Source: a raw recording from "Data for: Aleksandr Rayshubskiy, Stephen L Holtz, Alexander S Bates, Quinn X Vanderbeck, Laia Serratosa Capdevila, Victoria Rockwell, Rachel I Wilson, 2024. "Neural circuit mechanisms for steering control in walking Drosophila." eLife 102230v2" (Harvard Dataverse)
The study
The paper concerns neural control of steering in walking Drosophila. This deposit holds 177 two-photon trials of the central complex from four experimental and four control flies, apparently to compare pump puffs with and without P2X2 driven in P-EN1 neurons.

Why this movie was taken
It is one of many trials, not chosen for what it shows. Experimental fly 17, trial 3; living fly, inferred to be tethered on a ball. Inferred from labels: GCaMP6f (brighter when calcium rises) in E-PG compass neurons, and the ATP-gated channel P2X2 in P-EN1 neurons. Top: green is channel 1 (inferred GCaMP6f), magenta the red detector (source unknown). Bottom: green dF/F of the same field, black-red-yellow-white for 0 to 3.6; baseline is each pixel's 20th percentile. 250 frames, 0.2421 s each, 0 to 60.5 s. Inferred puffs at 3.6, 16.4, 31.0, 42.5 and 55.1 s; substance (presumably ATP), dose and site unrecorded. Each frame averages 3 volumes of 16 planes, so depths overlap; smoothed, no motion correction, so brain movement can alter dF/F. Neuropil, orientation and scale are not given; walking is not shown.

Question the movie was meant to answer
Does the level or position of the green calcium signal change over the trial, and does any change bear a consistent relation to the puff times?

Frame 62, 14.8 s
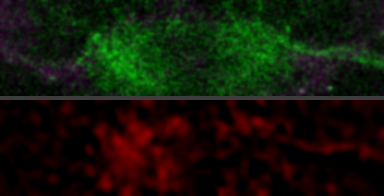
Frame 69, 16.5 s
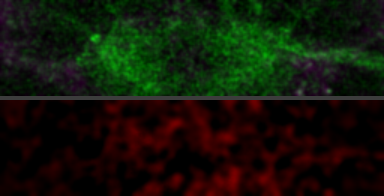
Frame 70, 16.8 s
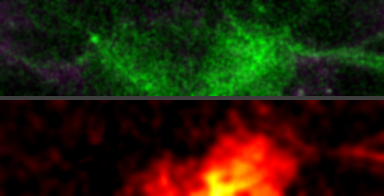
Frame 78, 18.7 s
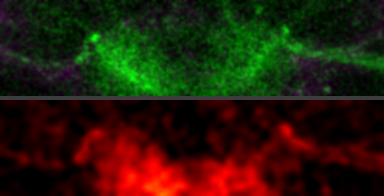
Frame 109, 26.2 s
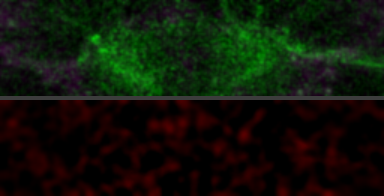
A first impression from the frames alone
A second event appears puff-locked: the elevated E-PG state ends about 4-5.5 s after every puff. The notes treat only the recruitment as tightly tied to puffs. The ring also falls to weak or no activity at a similar delay each time: about 8.3 s, 20.7-21.1 s, 36.4 s, 47.4 s and 59.3 s, which is roughly 4.7, 4.3-4.7, 5.4, 4.9 and 4.2 s after the puffs. The bump is in different places when it fades (far flank after puffs 1, 2 and 4; crest after 3 and 5), so the fixed delay is not simply one heading zone switching off. The fall from 46.7 to 47.4 s is abrupt. This could mean that the puff opens a time-limited high-gain state, for example lasting P-EN1 drive, a stereotyped bout of walking or slow inhibition, which ends independently of where the bump is. Silences also occur between puffs, so five cases could still be partly chance.

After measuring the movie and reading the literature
Evoked compass signal decays; no clear off-event
After each puff the fly's compass neurons light up for about a second and then fade over roughly three to five seconds, and these similar end times are no tighter than a simple repeated fading response would give, so they are not evidence of a second timed switch-off.

Two tests that the claim needs could not be run: walking speed, and the remaining puff trials of the 177 in the deposit. What follows rests on 17 testable puffs in four movies from three experimental flies, plus one control.

E-PG neurons carry a bump of activity in the ellipsoid body that reports heading; the source paper puffs ATP on P2X2-expressing P-EN1 neurons to make it jump. The first reader saw the ring return to weak activity at a similar delay after each puff in fly 17 trial 3 and proposed a second puff-locked event.

The return is real in 5 of 5 puffs: the ring mean reaches background at 3.4-5.1 s, mean 4.31, SD 0.67 s. Only 3 of 5 lie in the stated 4-5.5 s. That scatter is no tighter than for random reference times in puff-free periods (P 0.75), and the same holds in 4 of 4 movies. This was the reader's own refutation test.

Nor does the end look like a switch. Mean latency slides from 1.74 s at half height to 4.31 s at baseline, and the steepest fall is at 1.3-1.6 s in 5 of 5. An exponential fits better than a plateau and step in 5 of 5 puffs here and 16 of 17 overall; the best step falls in 4-5.5 s in 0 of 17. Decay predicted from the other puffs of each movie covers the observed end in 5 of 5 here and 13 of 17 overall.

The end does not repeat. It falls in that window in 2 of 12 puffs of the other experimental movies, and the same fly re-brightens at 3.5-5.5 s after one puff.

Several measurements go against a pure exponential. Four puffs end outside its prediction, and fly 17 trial 4 ends earlier on average than predicted. A fixed 1.15 s constant failed in two movies. An added late phase is favoured by uncorrected BIC in 2 of 5 puffs here and 7 of 17 overall, although not after correction, which has little power. The abrupt fall at 46.7-47.4 s is seen in one puff and is within puff-free fall sizes. A small dip at 4.4-5.6 s (p 0.04, uncorrected) is absent in 3 of 3 other movies.

Averaging can blur a step by less than a second and so could not create the early decay, but the dim crest and cut lower edge can make a moving bump look weaker. Turning may sustain the later phase, since E-PG amplitude varies with angular velocity (PMC5440168); this is untested.

The nearest paper, PMC12279373, analyses bump position rather than evoked level in the passages read. I conclude that this is the decay of the known response. A two-phase response remains a weak possibility.

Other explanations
1. Time-limited state with its own off-step at 4-5.5 s, independent of position (about 7%). For: late box favoured in 2 of 5 puffs by uncorrected BIC, one ending at 4.13 s and one at 3.89 s; fast fall in 1 of 5; marginal dip. Against: 0 of 17 single steps in the window, 0 of 3 other movies with a common end, latency moves with threshold.
2. A compensatory turn or walking stop shapes the shoulder and its end (about 35% as contributor; not exclusive). For: the bump travels up a flank while it fades and the paper reports turns 1.0-1.5 s after the jump. Untested: no walking data.
3. A short drive (about 1.2-2.4 s) blurred by GCaMP decay. Box with a 0.5 s decay is worse than exponential in 5 of 5 here and 15 of 17 overall (one tie, one better). It cannot be excluded as part of the first peak, but it ends well before 4 s.
4. Dim crest makes a bump look silent (about 20% as contributor). For: fading at 40-70 deg after 31.0 and 55.1 s; puff-free maxima 0.25-0.38 near the crest against 0.48-0.54 on the left flank. Against: puff 16.4 fades on the left flank.
5. Motion or display artefact (<3%): shift SD 0.88 and 0.65 px (largest single shift 6.7 px), no repeated frames, about 0.5% saturation.

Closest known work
PMC12279373 (opened, passages) is nearest: same experiment and signal; reports bump jump and variable return, not decay of level. PMC5440168 (opened, passages): E-PG bump amplitude varies with angular velocity and weakens when P-EN output is blocked; no ATP puff or off-latency. PMC10881397 (opened, passages): ATP on P2X2-expressing PFL2 neurons changes walking; another cell type. Green et al. 2019, the method cited by the source, was searched for by title and not returned; not read. Left as new: only the measured decay time and end latency of the evoked level in these four movies, a descriptive detail.

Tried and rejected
Whole-ring mask and sector levels; raw green and dF/F; relative and absolute thresholds; exponential, step, GCaMP-blurred box and exponential-plus-late-box fits; fixed-tau and leave-one-out decay simulations; random-time latency SD; dip test; fall size against puff-free windows; registration and repeated frames. Excluded as too late in the movie: fly17 t04 56.4 s and fly19 59.3 s. The fixed-tau simulation was replaced by leave-one-out because its tau was chosen near the fits; its two failures are reported. Background pools are small (18 snippets in t03), and long backgrounds were made by repeating snippets. Sector angles are approximate because the lower ring is cut off.
PROJECTION AND AVERAGING: each frame averages 3 volumes and 16 planes with spatial smoothing. The 0.24 s average plus GCaMP decay blurs a step by under about a second, so it could soften an off-step but not move it from 4-5 s to 1.3-1.6 s. Depth averaging and the cut lower edge can change apparent level as the bump moves, so part of the fade may be positional.

